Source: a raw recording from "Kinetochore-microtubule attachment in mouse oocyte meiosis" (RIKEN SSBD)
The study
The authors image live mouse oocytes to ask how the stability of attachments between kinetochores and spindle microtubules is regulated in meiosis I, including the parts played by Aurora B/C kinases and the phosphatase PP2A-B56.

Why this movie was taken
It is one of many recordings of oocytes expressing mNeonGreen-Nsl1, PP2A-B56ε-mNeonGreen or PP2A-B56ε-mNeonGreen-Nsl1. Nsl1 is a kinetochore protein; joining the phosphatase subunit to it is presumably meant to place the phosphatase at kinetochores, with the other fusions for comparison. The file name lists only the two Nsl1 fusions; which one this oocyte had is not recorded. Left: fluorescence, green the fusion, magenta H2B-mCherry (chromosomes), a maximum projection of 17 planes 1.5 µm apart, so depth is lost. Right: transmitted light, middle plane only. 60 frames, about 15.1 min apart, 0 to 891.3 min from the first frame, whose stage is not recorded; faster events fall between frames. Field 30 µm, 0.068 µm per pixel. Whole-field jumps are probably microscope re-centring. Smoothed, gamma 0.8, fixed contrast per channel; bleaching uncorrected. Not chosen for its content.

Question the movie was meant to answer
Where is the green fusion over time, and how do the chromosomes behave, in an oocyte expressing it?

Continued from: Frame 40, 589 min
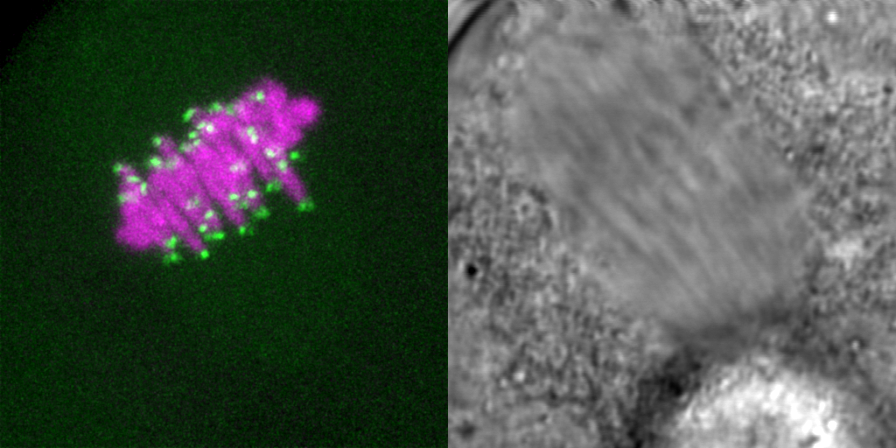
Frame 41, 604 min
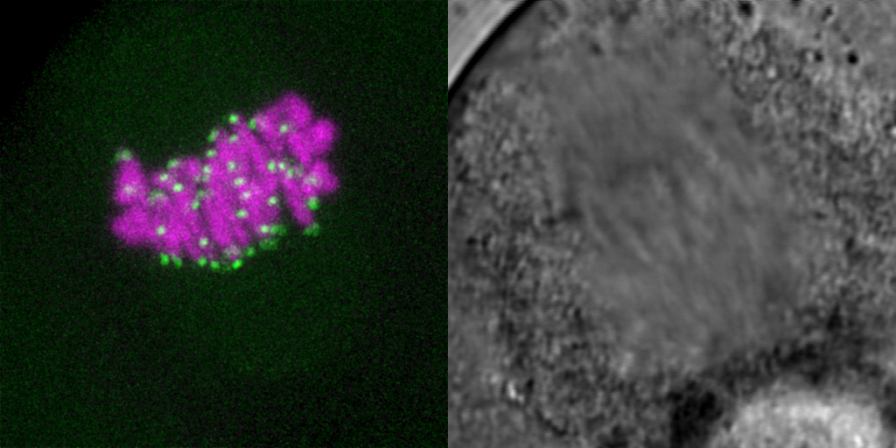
The oocyte remains in metaphase I, but the order it had gained along the plate has partly loosened. Kinetochores facing the far pole still form a fairly continuous row. On the cortical side, the row breaks up and the plate develops a notch. A tapered body now stands out at one rim, with a focus at its poleward tip and a fainter one about 2 µm behind. It may be a bivalent drawn toward the cortical pole, but its partner kinetochores cannot be assigned.

At the other rim, rounded chromatin lobes separate more clearly, while the rod that protruded at 589 min still points toward the far pole. The plate also turns by roughly 10° and fibre streaks look less crisp, so the spindle may have tilted in depth, exaggerating this disorder.

Spindle and cell edge move largely together, giving little evidence of further migration. Homologues have not separated about 9 h after envelope breakdown, and the fusion stays at kinetochores.

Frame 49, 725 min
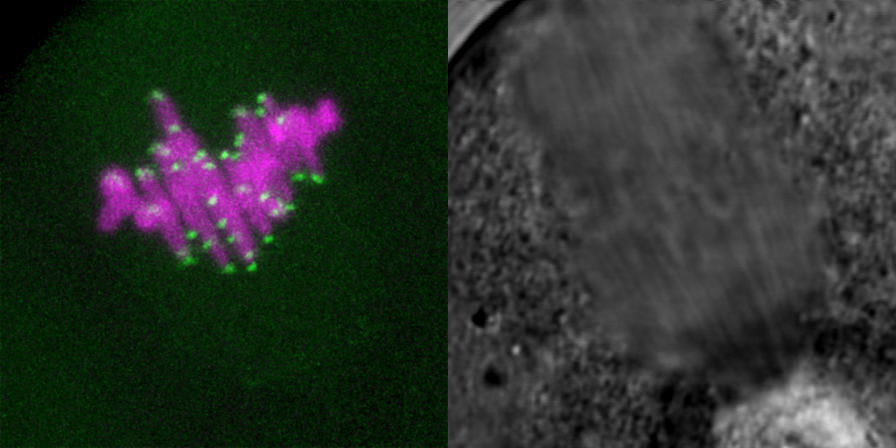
The oocyte is still in metaphase I about 11 h after envelope breakdown, past the seven to ten hours common in other mouse oocytes. Three other oocytes recorded for this set separate their homologues about 4.5–7 h after breakdown, so a delay or arrest now seems likely. Persistent checkpoint signalling from unsettled attachments could explain it, as could fusion expression or imaging stress.

The plate keeps losing and regaining order. At 619 min its bivalents form parallel rods while two rounded bodies stand apart on the cortical side; they merge back by 650 min. A narrow rod then emerges toward the cortical pole, its tip kinetochores about 4 µm beyond the inner row at 680 min, partly retracting by 710 min and extending again by 725 min as the notch deepens. This suggests fluctuating poleward pulling; a homologue that separated early cannot be excluded, because its base is buried. Most homologues seem still joined.

The spindle also rocks back and forth by about 20°. Diffuse fusion signal dips with the transmitted light until 634 min, then nearly triples by 725 min although transmitted light stays dim. Slow accumulation of cytoplasmic signal under passing illumination changes fits this better than imaging alone; kinetochore foci persist.

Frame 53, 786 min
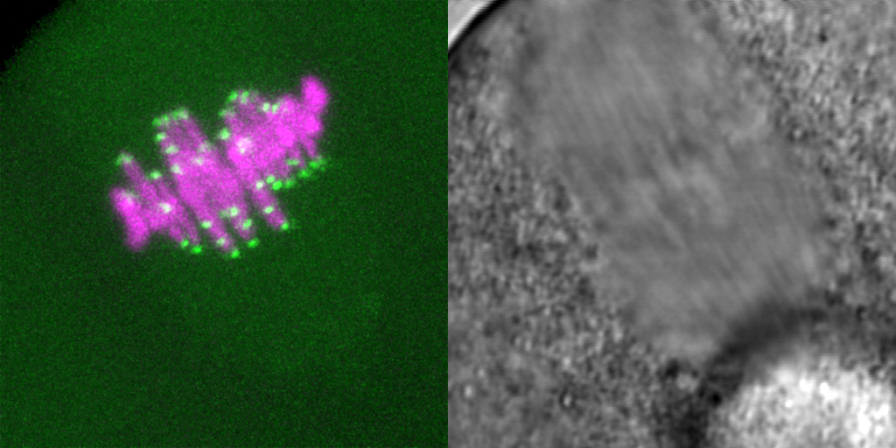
The oocyte remains in metaphase I, still pulling individual chromosome ends beyond the plate and drawing them back. The cortical-side rod shortens by 755 min while another extends toward the far pole, its tip kinetochore reaching about 3 µm beyond the row at 755 min. By 770 min both lie closer to their neighbours. This reversal weakens the case for an early-separated homologue on the cortical side and favours fluctuating tension on joined bivalents, though buried bases still hide their partners.

The plate and spindle axis turn by about 10°, mostly between 755 and 770 min. Bivalents then resolve into parallel rods, and by 786 min most outer kinetochores form two opposing but stepped rows, leaving a cleft on the cortical side.

About 12 h after envelope breakdown, anaphase has still not begun, strengthening the delay or arrest reading without explaining it. Diffuse signal in the fusion channel rises at 786 min as transmitted light also brightens, so an imaging change is plausible; kinetochore foci persist.

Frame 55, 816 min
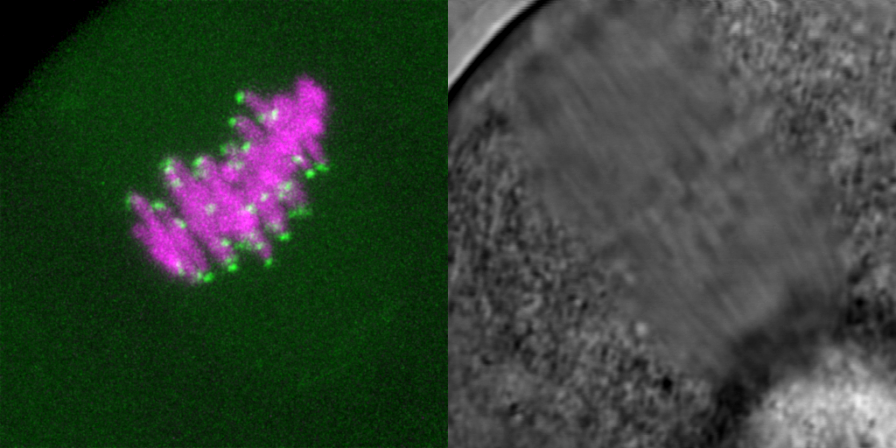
The oocyte still holds metaphase I about 12.7 h after envelope breakdown, and its plate is remodelled again without homologues separating. The cleft on the cortical side closes by 801 min as the chromatin beside it becomes continuous. By 816 min, two narrow tips at one rim each carry a kinetochore toward the cortical pole, probably on bivalents under fluctuating tension, though their bases are buried.

At the opposite rim, the rounded chromatin of 786 min becomes an elongated bundle parallel to its neighbours, with kinetochores at both ends and a gap along its inner side. This rim may have gained bipolar tension. The plate's outline slants by about 13° more and its bivalents by 5–10°, while the fibre streaks hold nearly the same angle, so chromosomes are probably rearranging within the spindle more than turning with it, though changed tilt could contribute.

The cell edge shifts with the spindle, giving little sign of further migration. Diffuse fusion-channel signal falls as transmitted light dims, strengthening the imaging explanation for its peak at 786 min; kinetochore foci persist. Nothing here explains the delay or identifies the fusion.

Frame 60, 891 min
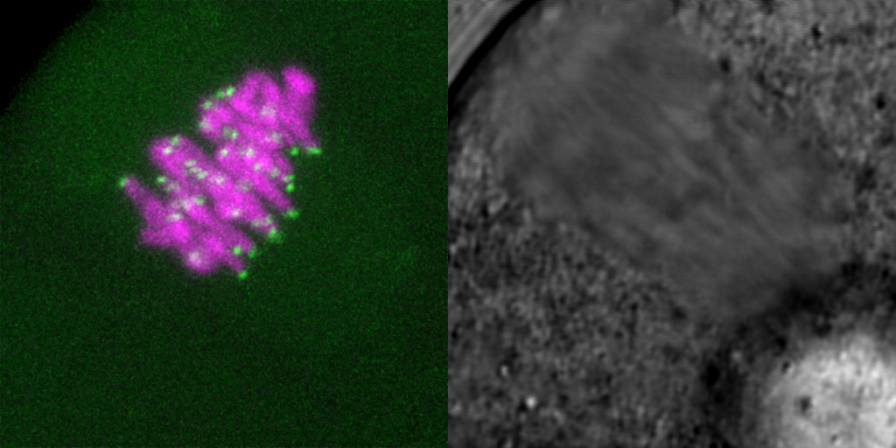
The oocyte ends the recording still in metaphase I, about 14 h after envelope breakdown, with no homologue separation or polar body in view. This strengthens the delay or arrest reading, although a later anaphase cannot be excluded.

The spindle turns again, bivalents and fibre streaks swinging together by roughly 10–20°, and its bivalents keep shifting. The cortical-side cleft reopens by 831 min, is bridged by 876 min and returns as a shallower notch at 891 min. At the rim bundled at 816 min, a narrow rod keeps its kinetochore toward the cortical pole while arms bulge outward beside it. At the other rim, two cortical-side tips still project at 876 min, but are replaced by rounded lobes at 891 min. Fluctuating tension could do this, but many foci now overlie chromatin and fibre streaks look less crisp, so the spindle has probably tilted in depth too.

The fusion stays kinetochore-localised. Recurrent movements suggest attachments are not rigidly locked, but neither they nor the missing anaphase reveals whether PP2A-B56 was tethered.

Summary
The oocyte builds a bipolar spindle and stretches its bivalents across it, but never separates the homologues. It starts in prophase I, chromatin around the nucleolus and fusion in large chromatin-associated foci. Envelope breakdown at 45–60 min, probably driven by Cdk1, accompanies condensation and dispersal of the foci into kinetochore-like puncta. From 91 to 196 min the bivalents spread into an irregular ring, most peripheral kinetochores facing inward, as if arms were pushed off an early microtubule ball. Between 227 and 287 min they straighten along a common axis, tip foci about 5 µm apart against 2–3 µm before. This indicates opposing pulls, probably resisted by chiasmata. One stray bivalent is recovered by 332 min. The metaphase plate then persists, its edges repeatedly remodelled, while the spindle turns and, from 529 to 589 min, probably approaches the cortex. At 891 min, about 14 h after envelope breakdown, no anaphase has occurred.

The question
This movie answers the question partly. Localisation is clear: the fusion sits in chromatin-associated clusters and nucleolar-surface patches at 0 min, then in kinetochore-like foci from about 91 min (see 196, 378 and 589 min) until the end. From 91 to about 360 min the foci nearly double in brightness while diffuse signal fades to the display floor, probably because more fusion loads onto kinetochores. Diffuse cytoplasmic signal climbs again from about 529 min; its peaks at 589 and 786 min follow brighter transmitted light, but the slow rise does not. Chromosome behaviour is also clear in outline: dispersal, biorientation of most bivalents by 287 min, correction of a stray one (302–332 min), and long, restless metaphase (378–891 min). Projection and overlap hide many kinetochore pairs. Because the fusion is unidentified and no matched control is labelled, the movie cannot show what kinetochore PP2A-B56 does to attachment stability.

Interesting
1. A bivalent nearly 7 µm clear of the plate, both foci poleward at 302 min, is stretched by 317 min and back at the plate by 332 min. It probably replaced a same-pole attachment with bipolar ones, so correction still works here. Fairly confident for this bivalent; test with labelled microtubules, imaging every minute, and Aurora B/C inhibition.

2. Metaphase lasts beyond the usual seven to ten hours, although the spindle probably migrates; three other oocytes recorded for this set, their fusions also unrecorded, separate homologues about 4.5–7 h after breakdown. Positioning may proceed without anaphase, with checkpoint signalling holding the oocyte. The absence of anaphase is certain, its cause a guess. Test with Mad2 or securin reporters, Mps1 inhibition, and uninjected and Nsl1-only controls under the same imaging.

3. In prophase the fusion forms flat patches on the nucleolar surface as well as round foci; one other oocyte of the set shows similar patches, while two show only faint or no foci. Centromeric chromatin may be spread there, or overexpressed fusion may bind elsewhere. The pattern is clear, its meaning uncertain. Test by co-staining CENP-A, satellite DNA and endogenous Nsl1, and lowering expression.

